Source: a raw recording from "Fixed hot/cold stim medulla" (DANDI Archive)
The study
The authors image neurons in live larval zebrafish by two-photon microscopy while the water flowing past is warmed and cooled, to ask how neurons of the medulla represent hot and cold stimuli.

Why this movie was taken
It is one of many recordings. Optical planes through the hindbrain were recorded one after another, each during its own run of the temperature sequence. This is plane index 5 of fish 90 (5 days post fertilisation, nac -/-; Elavl3-H2B:GCaMP6s), aimed at the medulla; neighbouring regions may be included. It was not chosen for what it shows and may be uneventful. One grey panel: each small spot is a neuronal nucleus, brighter when that neuron is active. 171 frames, each a 6.3 s average of 15 raw frames, cover 0-1068 s; 0.893 µm per pixel; fixed contrast, gamma 0.75, light smoothing. Approximate temperatures: 24.8 °C at start; cooling to 18.4 (26-77 s); stepwise warming, with small dips, to 33.9 (77-225 s); about 32.4 until 321 s; 18.3 by 414 s, held to 497 s; 25 (539-623 s); 32 (662-733 s); 25 (811-866 s); 18 (920-970 s); 29 (1007-1022 s); 25.3 at 1051 s; 30.1 at end. Motion and bleaching are uncorrected; focus may drift, speckle is photon noise, averaging hides fast events, and the picture may be rotated or mirrored.

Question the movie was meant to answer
Does the brightness of nuclei in this plane change with water temperature and, if so, which nuclei, where and when?

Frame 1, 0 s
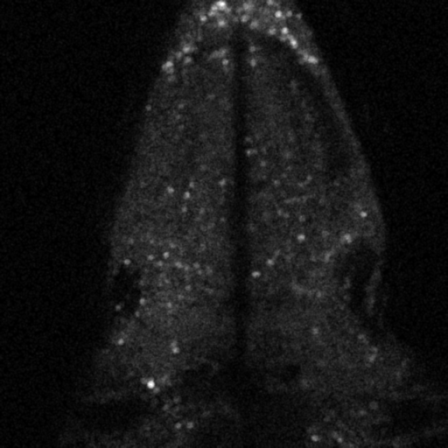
The system is the hindbrain of a 5-day-old zebrafish, whose medulla turns sensory input into motor and autonomic commands. Its two halves flank a dark midline that probably contains few labelled neuronal nuclei. From other work in larval zebrafish, trigeminal and other sensory neurons detect water temperature and pass it to hindbrain circuits, where some neurons follow heating or cooling and others respond mainly to change. These circuits help set swimming and turning. H2B:GCaMP6s reports each neuron's calcium from its nucleus. Nuclear calcium follows firing slowly, so the signal shows sustained activity better than single spikes.

The experiment cools and warms the water repeatedly, which should separate temperature-linked neurons from those that are spontaneously active or drifting.

At 24.8 °C, before the first cooling, the tissue is at baseline. Most nuclei are dim, while brighter ones are scattered through both halves, crowd the narrow end (probably the caudal medulla, though orientation is not given) and include one very bright nucleus in the broad end. These neurons may be tonically active, but a single frame cannot distinguish activity from high indicator expression or better focus. The paired dark lateral pockets lack labelled neurons and are possibly the ear region.

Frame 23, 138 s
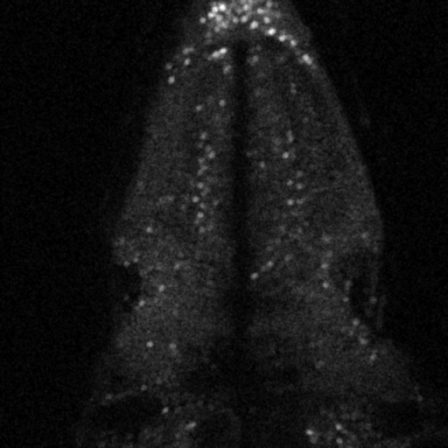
Cooling appears to recruit a group of neurons on both sides of the hindbrain, beside the dark lateral pockets. These clusters are quiet just before cooling, begin to brighten by 44 s, and are strongest at 69-75 s, near the coldest point. They are weaker by 94 s, after warming starts, and back near baseline by 113-138 s. The timing suggests cold-driven input, probably relayed from sensory neurons, but one cycle cannot separate tracking of cold from a response to falling temperature, or from swimming.

Cold also brightens other populations. Nuclei crowding the narrow end brighten during cooling and are about 30% dimmer by 113 s. The columns flanking the midline rise modestly to about 81 s and drop by 94 s, and some neurons toward the broad end brighten at 69 s.

Nearly all narrow-end nuclei stay in place from 25 to 138 s, so depth hardly shifts there and these are probably real calcium changes. Cold can brighten the indicator itself, but nuclei are affected very unequally. The very bright broad-end nucleus is lost before cooling, so it is not evidence of a cold response.

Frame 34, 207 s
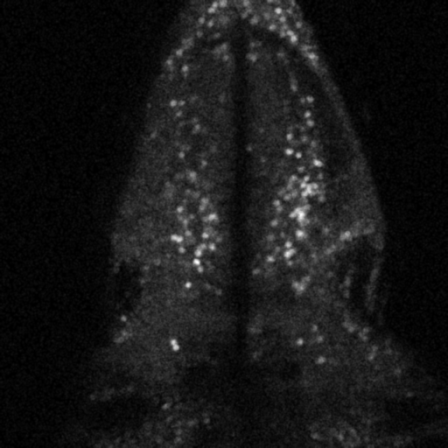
Strong warming coincides with recruitment of a large neuronal population in the columns flanking the midline. These columns are sparse at 138-151 s. One side brightens from about 163 s and strengthens by 176 s, while the other lags and becomes prominent at 195-207 s. Some nuclei persist through several of these frames as they brighten, suggesting sustained firing rather than brief flicker. Between about 160 and 195 s the water dips from 30.7 to 28.7 °C, yet the columns stay bright and the lagging side keeps rising, so rising temperature is not needed moment by moment; slow nuclear calcium or provoked swimming could also sustain them.

A close pair toward the broad end also brightens after 176 s. Nuclei beside one lateral pocket brighten at 163-182 s, then fade by 207 s, so this region is not active only in cold.

Most narrow-end nuclei are still in place at 176 s, when one column is already bright, so the first recruitment is probably real activity. By 207 s the pocket border and narrow end have changed, and movement in depth may add to the later rise or to the lag between sides.

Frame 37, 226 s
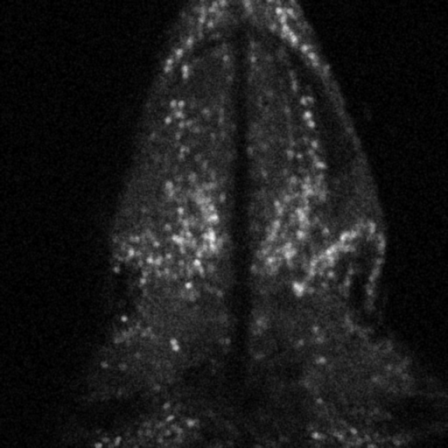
Near the heat peak, activity appears to spread from the midline-flanking columns to neurons beside both lateral pockets. On the side where the column was slower to brighten, lateral nuclei are almost silent at 207 s, a few show by 214 s, and a cluster is bright by 220 s. On the other side, a band along the pocket margin strengthens more gradually through 226 s. Because this region also brightened in cooling, it may respond to strong thermal change of either sign, contain intermingled hot- and cold-driven neurons, or follow provoked swimming; single-nucleus matching would be needed to decide.

The later column fills in, while the upper part of the other becomes sparser, so the two sides are now more balanced. A lone nucleus and the close pair hold their places, arguing against a large sideways shift. However, the pocket margin changes and nuclei blur together by 226 s, so movement in depth probably explains some of the apparent recruitment.

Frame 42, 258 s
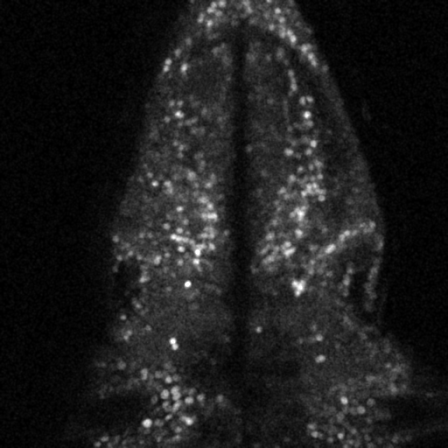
With the water now held near 32 °C, the heat-associated populations separate in time. Many neurons in the midline-flanking columns stay bright through 258 s, although the columns thin, so their activity may follow sustained warmth rather than only rising temperature. Neurons beside both pockets instead decline: one cluster is still crowded at 232 s and sparse by 245-258 s, while the opposite marginal band weakens more slowly. This suggests adaptation or a response to temperature change, or the end of provoked swimming. Lateral nuclei are distinct at 232 s, when the blur at 226 s has cleared, so blur alone did not create that recruitment.

The lone nucleus and the close pair remain bright, consistent with persistent firing. Toward the broad end, large round nuclei emerge on both sides from 239 s and are prominent by 245-258 s. They could be late-recruited neurons, but the narrow end also fills with nuclei, making a slow shift in depth at least as likely.

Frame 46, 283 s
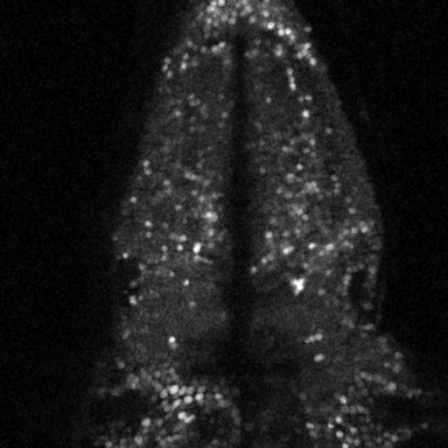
With the water still near 32 °C, the midline-flanking columns dim modestly on both sides by 276-283 s. Many column neurons are bright at 264-270 s; by 283 s about four in five are still found in place, roughly 15% dimmer. This is a partial dip rather than silence, so adaptation is at most slight over this hold; fluctuating drive or a change in any provoked swimming could explain it, and swimming was not measured here.

A tight cluster medial to one pocket stays bright throughout, as do a few column nuclei, so some neurons may fire tonically. The lone nucleus dims progressively, and one member of the close pair almost disappears. One neuron at the lateral edge brightens at 276 s and is dim again by 283 s, more like spontaneous activity than a response to steady heat.

Large broad-end nuclei, including a row curving toward the midline, are now conspicuous, and most hold their places from 270 to 283 s. Slow recruitment by sustained warmth is possible, but depth shift earlier in this hold could have brought them into view.

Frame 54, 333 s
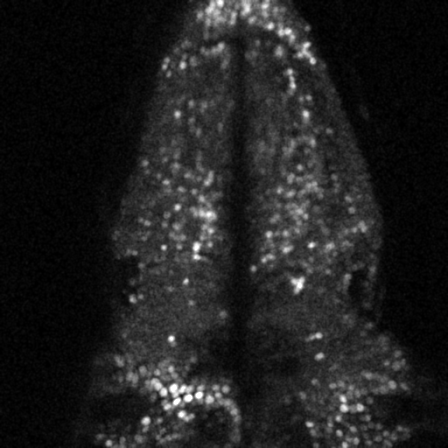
The midline-flanking columns stay active through the warm hold: the water is near 32 °C until 321 s, and by 333 s cooling has only just begun. Column neurons recover from their dip by 308 s and most hold their places to 333 s, so sustained warmth does not silence them and any adaptation is slight.

Large broad-end neurons form the clearest new change. An arc there becomes fuller, and nuclei kept in place from 308 to 333 s brighten by about a third. Because most hold their positions, rising calcium is likely, although slow movement in depth may contribute. Its timing fits a slow response to prolonged warmth better than one to the cooling that has just started.

Neurons beside the pockets have not yet repeated their cold recruitment, but in the first cooling they were clearly brightening only about 18 s after onset, so this is not yet a failed test.

At 308 s a cluster beside one pocket appears, then is gone by 314 s. Nuclear calcium usually fades more gradually, so a brief tissue movement, perhaps attempted swimming, is as plausible as a burst of firing. The tight medial cluster stays bright.

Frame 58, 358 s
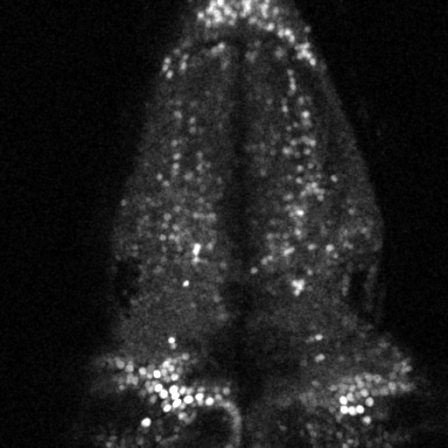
A large broad-end population brightens strongly on both sides as the water cools from 32 to about 27 °C. It had been rising before cooling, but nuclei bright at 358 s are only about three quarters as bright at 333 s, and more than three quarters are already in place then. This is probably rising calcium in the same neurons, with some added cells from movement in depth. A slow response to the preceding warmth or a response to cooling from it could explain the timing.

Falling temperature alone does not clearly recruit the neurons beside the lateral pockets. By 358 s cooling has lasted about 37 s, yet they show only scattered, unsustained brightening. This tentatively favours absolute cold as the trigger; water below about 23 °C is the better test.

The midline-flanking columns change little overall, although a bright inner group fades on one side, so falling temperature does not promptly silence them. At 346 s, nuclei smear along the body axis and sharpen again by 352 s, indicating tissue movement, perhaps attempted swimming. The tight medial cluster stays bright.

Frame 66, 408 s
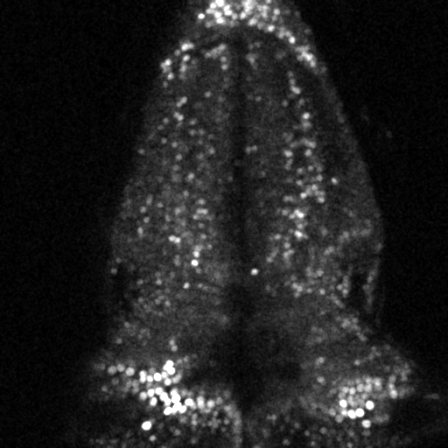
Deeper cold appears to recruit neurons beside both lateral pockets again. Only a few faint nuclei show there through 383-390 s, but scattered groups stand out medial to both pockets by 402-408 s. The water was then about 19-20 °C and had passed 22-23 °C, roughly where the first recruitment began, some 10-20 s earlier. This supports absolute cold over falling temperature as the trigger, although slow nuclear calcium could delay the signal.

Two other populations do not follow temperature simply. Broad-end neurons reach their brightest by about 402-408 s, mostly in the same places as at 358 s, so this peak is probably calcium rather than newly exposed cells. The midline-flanking columns are still about as bright as in the warm hold, despite a fall of some 13 °C. Persistent firing, unmeasured swimming or a depth shift could explain that.

A neuron beside the midline brightens by 402 s and stays bright, while the lone nucleus dims. The tight medial cluster breaks up by 402-408 s, so its earlier steadiness no longer establishes tonic firing; it may have quietened or left the plane.

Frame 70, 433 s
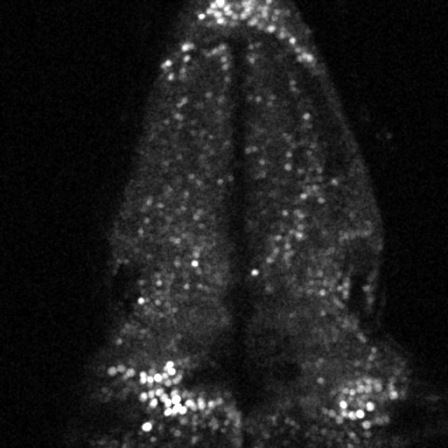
The midline-flanking columns lose activity as the water settles at about 18 °C, well after the heat that first accompanied their recruitment. Both sides dim gradually, and on the slower-fading side many nuclei keep their positions as they weaken, leaving mostly an inner chain near the pocket. Loss of a lasting heat drive, adaptation or cold itself could explain this.

Neurons beside the pockets remain recruited: most nuclei bright medial to them at 408 s are still in place at 433 s, at about nine tenths of their brightness. Continued cooling is therefore not needed to sustain them, which supports absolute cold, although provoked swimming or slow nuclear calcium could prolong the signal.

The broad-end neurons begin to dim but keep their arrangement, so falling calcium is more likely there than loss from the plane. Two bright neurons near the midline, including the one that brightened by 402 s, stay bright, consistent with sustained firing. A neuron at one pocket's margin brightens only at 433 s, too recently to interpret.

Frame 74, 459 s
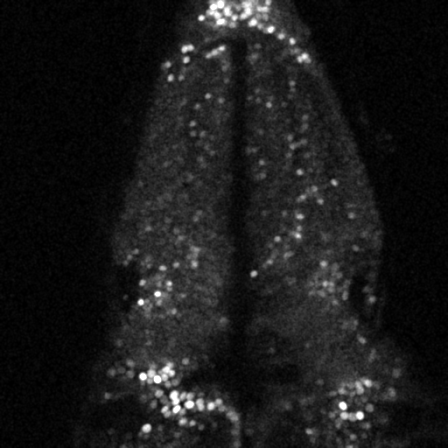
Constant cold strengthens the neurons beside one lateral pocket and holds the opposite group active. The margin neuron that appeared at 433 s stays bright in place through 459 s, consistent with sustained firing. Next to it, one neuron strengthens from a faint spot at 440-446 s to a bright one at 452-459 s, and several others emerge at 452 s. A looser group medial to the opposite pocket persists. With the water steady near 18 °C, delayed cold drive, intermittent activity or unmeasured swimming attempts could explain the added cells. Most nuclei here keep their places from 446 to 459 s, so drift is unlikely to be the sole cause.

Broad-end neurons are now losing signal. Nearly all those bright at 446 s are still found at 459 s, about a fifth dimmer, which fits falling calcium in the same cells.

The midline-flanking columns thin further on the quieter side, while the opposite inner chain partly persists. Of the two bright neurons near the midline, one fades almost to its neighbours' level and the other dims modestly, so neither is steadily driven by cold.

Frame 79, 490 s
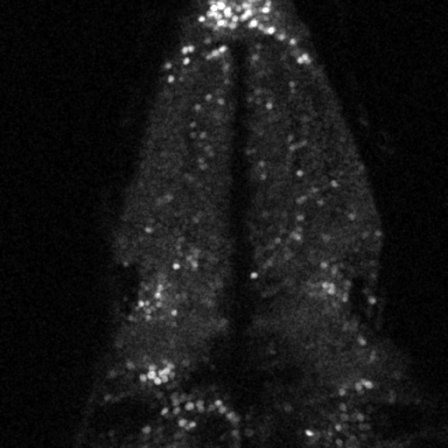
Steady cold at about 18 °C keeps the groups beside both pockets active, although individual neurons take different courses. The margin neuron that had looked sustained dims from about 471 s and is only moderate by 490 s, and its strengthened neighbour also weakens. Another neuron in this group brightens by 471 s and stays visible, while beside the opposite pocket a loose cluster thins to a few nuclei that become brighter from 477 s. Overall, about seven in ten nuclei bright at 459 s are still found at 490 s, roughly a fifth dimmer. A sustained cold response with turnover among its cells fits better than prompt adaptation; unmeasured swimming could contribute.

The inner chain of the midline-flanking column keeps fading, with several nuclei holding position as they dim, consistent with falling activity. The neuron beside the midline stays bright, so it may fire steadily, though high indicator expression is possible.

Broad-end neurons fade strongly, by roughly half since 446 s among those still traceable, while keeping their arc. They therefore do not track steady cold. The narrow end is nearly unchanged in arrangement and bright, arguing against a large depth shift there.

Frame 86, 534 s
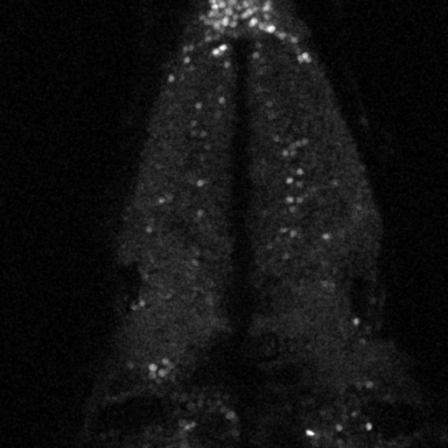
Rewarming from about 18 °C silences much of the population beside both lateral pockets, repeating what followed the first cold episode and strengthening its link to cold. The group beside one pocket is strong at 496-508 s, as warming begins, thins by 515 s and is nearly gone by 528 s. The opposite group fades later, mostly by 534 s. Loss of cold drive, with slow nuclear calcium clearance, would produce such a decline, though the end of provoked swimming could too. Narrow-end neurons also dim by about a quarter while most keep their places, so depth drift alone does not explain the loss.

The neuron beside the midline dims from 515 s and is lost by 528 s. This weakens the 490 s suggestion of steady firing or high expression and leaves a cold link possible.

The broad-end arc and a compact cluster beside it continue their decline, with several nuclei holding position.

In one midline-flanking column, several nuclei brighten only at 534 s, near 24 °C. They form a chain like the one seen at 119-138 s, also near 25 °C, so this may be a return to the resting pattern rather than a heat response.

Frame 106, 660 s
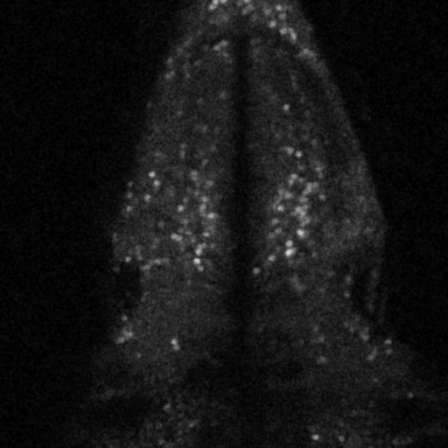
A second heating again recruits neurons in both midline-flanking columns, strengthening their link to warmth. They stay sparse at 641 s, near 28 °C if warming was even, but are crowded and bright by 660 s, near 32 °C, roughly the range of the first recruitment. Neither column clearly lags now, so the earlier lag was probably not a fixed difference between sides. Absolute heat, rising temperature and provoked swimming remain unseparated.

During the long hold at 25 °C the columns return to a sparse chain of nuclei closely matching the pattern at 113-144 s, also near 25 °C. Its slight weakening between 553 and 616 s is small beside the heat response, so this is better read as a resting pattern than a separate response to warming. A diagonal row reaching toward the midline persists through the hold, its innermost neuron still bright, suggesting sustained activity. The broad-end neurons are almost dark throughout the hold.

More nuclei also appear beside both pockets by 660 s. However, the narrow-end arc and broad end rearrange as the water warms, so heating-linked movement in depth probably brings some responders into view.

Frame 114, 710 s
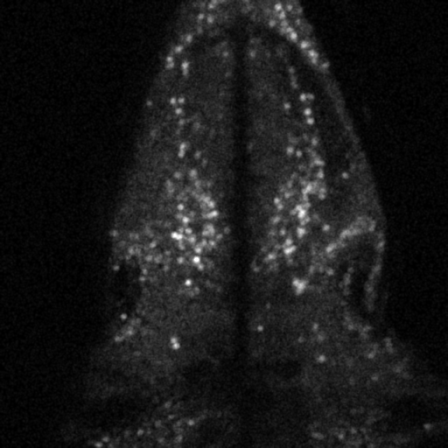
Steady warmth near 32 °C keeps the midline-flanking columns active, so rising temperature alone is not needed to sustain them. Many nuclei bright at 666 s hold their positions through 710 s, and one column becomes fuller by 704-710 s. Lasting heat input, slow nuclear calcium or continued swimming could explain this. By 710 s the bright pattern closely resembles that of the first heating at 238 s and differs from the 25 °C pattern, so largely the same neurons are seen again. They also stayed active through the first warm hold.

Neurons beside the pockets behave differently. One group brightens from 666 s, peaks at 691 s and weakens by 704-710 s, while a band along the opposite pocket strengthens gradually. This resembles the first heating, favouring a transient heat response on one side, though tilted depth drift could produce opposite changes.

Drift remains likely: chains reaching toward the narrow end appear on both sides as its arc sharpens, and the narrow end takes on the arrangement it had in the first heating. The same depth may therefore be part of why the same cells reappear. A compact cluster medial to one pocket, probably the earlier tight cluster, also re-emerges.

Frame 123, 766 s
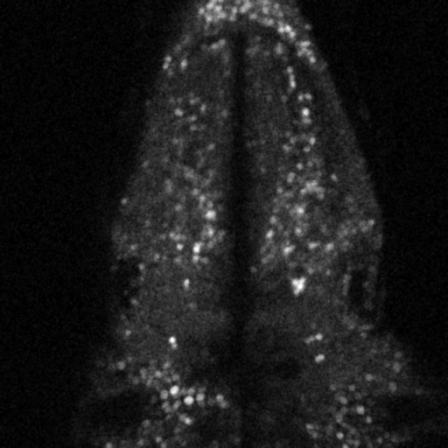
Cooling from 32 °C is accompanied by falling activity in both midline-flanking columns, as expected if they lose heat drive. They stay crowded through the rest of the warm hold to 741 s, thin from 748 s and are modestly weaker by 766 s, near 29 °C if cooling is even, with several nuclei dimming in place. In the first cooling they held on far longer, until the water was near 18 °C, so temperature alone does not set their activity. Adaptation, swimming or a difference in depth could explain the contrast. Neurons beside both pockets decline too, mainly after 748 s, including the band that had strengthened gradually.

Large round broad-end neurons emerge from 741 s and are brightest by 766 s, while the narrow end fills in. They emerged in the same way late in the first warm hold, so they may respond slowly to sustained warmth or, here, to cooling from it. Temperature-linked movement in depth probably contributes. The tight medial cluster brightens as its neighbours fade, while the lone nucleus dims only by 766 s, so the decline is not uniform.

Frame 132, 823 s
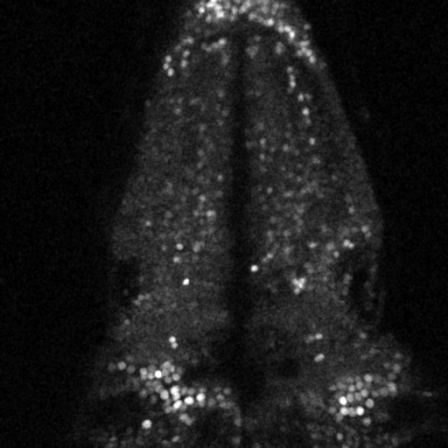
Broad-end neurons become strongly active again on both sides as the water cools from 32 to 25 °C. Most nuclei bright at 823 s are already in place by 785 s, and nearly nine in ten bright at 358 s can be found again at 823 s, so largely the same population has returned after both warm periods. They dip briefly at 804 s and recover by 817 s without changing places, which suggests shared input or a brief disturbance such as attempted swimming. Returning to the same depth could still help to reveal them.

The midline-flanking columns quieten further, consistent with loss of heat drive. The fall is not smooth: many nuclei are distinct or bright again at 785-792 s, near 27 °C, then weaken sharply by 804 s and stay dim through 823 s, after the water reaches 25 °C. A brief return of firing or provoked swimming could explain the rebound.

One neuron beside the midline, at the inner end of the diagonal row, is faint at 779-792 s, bright by 804 s and steady in place afterwards. If it is the cell seen at 402 s, it needs neither strong cold nor continued cooling. A few neurons at the nearby pocket margin brighten at the same time. The lone nucleus stays bright.

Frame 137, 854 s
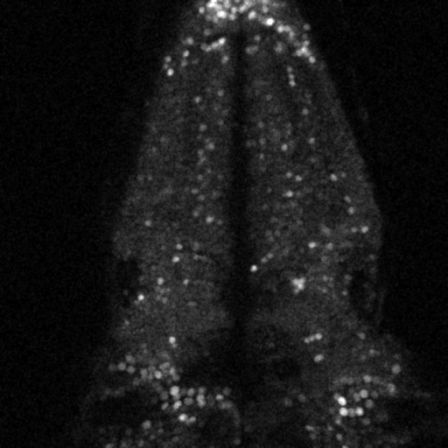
Under steady 25 °C water, activity does not settle evenly, so some of these neurons change without a new temperature step. Beside one pocket, a margin neuron brightens from 836 s and a small group joins by 842 s, persisting to 854 s. Because cooling has stopped and the next cold step has not begun, cold alone does not explain them; intermittent firing, unmeasured swimming or depth drift could.

The broad-end neurons peak around 829 s and then fade, although the temperature is steady. About three quarters of those bright at 823 s are still found in place at 854 s, about a quarter dimmer, so falling calcium is more likely than loss from the plane. They therefore follow recent thermal history or their own dynamics rather than present temperature.

On the side of the margin neuron, the lone nucleus dims in place from 842 s and is faint by 854 s, and one member of the close pair also fades, consistent with slow nuclear calcium clearance after firing falls.

The midline-flanking columns stay sparse, as expected without heat. The neuron beside the midline remains bright, dimming slightly at the end, which supports sustained activity at 25 °C. The tight medial cluster hardly changes.

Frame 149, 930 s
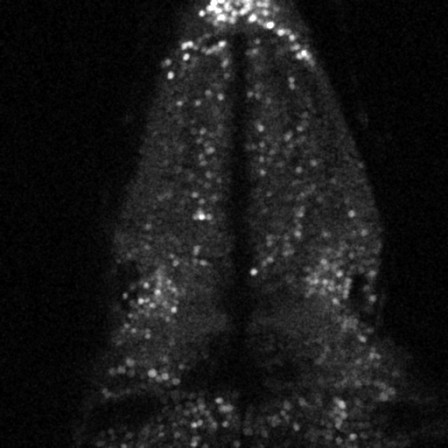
Cold again recruits neurons beside both lateral pockets, now for the third time. Both sides are sparse at 867 s, begin to brighten by 880 s, near 23 °C if cooling is even, and fill in to dense groups by 917-930 s as the water reaches 18 °C. About six in ten nuclei bright at 930 s are also found at 69 and 459 s, far above chance, so much of the same population returns each time. The onset falls near the same temperature as in the first cooling, whereas cooling from 32 to 25 °C recruited no such groups. This strengthens absolute cold, or cooling within a cold range, over falling temperature alone; cold-provoked swimming remains possible.

The midline-flanking columns also partly refill by 917-930 s, including a bright trio on one side, so the columns are not purely heat-linked. The neuron beside the midline dims around 880-892 s, then recovers in place.

The broad-end neurons rise only slightly in this cooling, which did not directly follow a warm hold, and a partly different set is visible. The tight medial cluster fades from 880 s and disappears by 905 s, as in the previous cooling. Depth must change in this part, but most narrow-end nuclei keep their places from 867 s, so drift alone is unlikely to create the pocket response.

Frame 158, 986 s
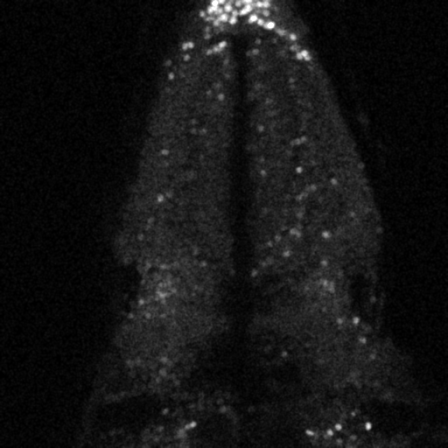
Constant cold holds many neurons beside both lateral pockets active, and warming then coincides with their loss, now for the third time. Both groups stay conspicuous through the 18 °C hold, though the group on the side of the diagonal row thins by 967 s. Both are still clear at 980 s and then weaken sharply by 986 s, near 22 °C, close to the temperature at which they were recruited. This supports absolute cold over cooling itself, although cold-provoked swimming remains possible. The first sharp drop takes only about 6 s, fast for nuclear calcium to clear, so a brief movement or depth shift may add to it.

The crowded narrow-end neurons stay very bright through the hold and begin to dim by 986 s. Nearly all keep their places across this step, so here the fall is probably a real loss of signal with warming, part of which could be the indicator dimming directly with temperature.

The midline-flanking columns fade earlier, during steady cold: the bright trio is much weaker by 942 s, and the neuron beside the midline dims before warming. These changes fit adaptation or intermittent firing. The columns show no heat recruitment yet, as expected below about 28 °C.

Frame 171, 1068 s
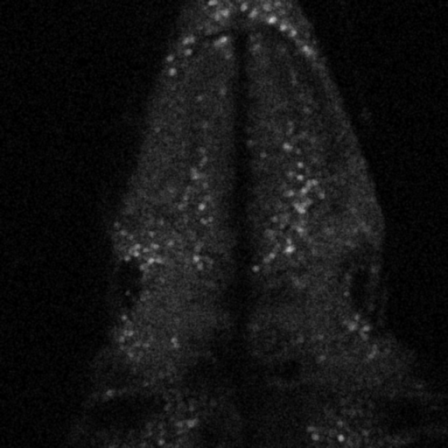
Rewarming to 29 °C recruits both midline-flanking columns for a third time, strengthening their heat link. They are sparse at 999 s, near 26 °C, show distinct chains by 1011 s and are fuller by 1030 s. The response is weaker than at 32-34 °C, as expected if it grows with temperature. Most nuclei bright at 1030 s hold their places through 1055 s, after cooling to about 26 °C, at nearly the same brightness, so slow nuclear calcium or persistent firing probably outlasts the heat.

Neurons at one pocket's narrow-end margin, opposite the diagonal row, follow temperature more closely: they are bright at 1030 s, weaker at 1043-1055 s and brighter again at 1068 s as the water rewarms. Provoked swimming could contribute.

The remaining cold-recruited groups, lying more medially, vanish by 999 s. This favours separate neighbouring heat and cold populations over one responding to both. Narrow-end nuclei dim by about 30% between 980 and 1005 s while most keep their places, so they too lose signal on leaving the cold rather than simply leaving the plane. The neuron beside the midline disappears briefly, so some movement may still contribute.

The broad-end neurons stay almost dark after this shorter, milder warming.

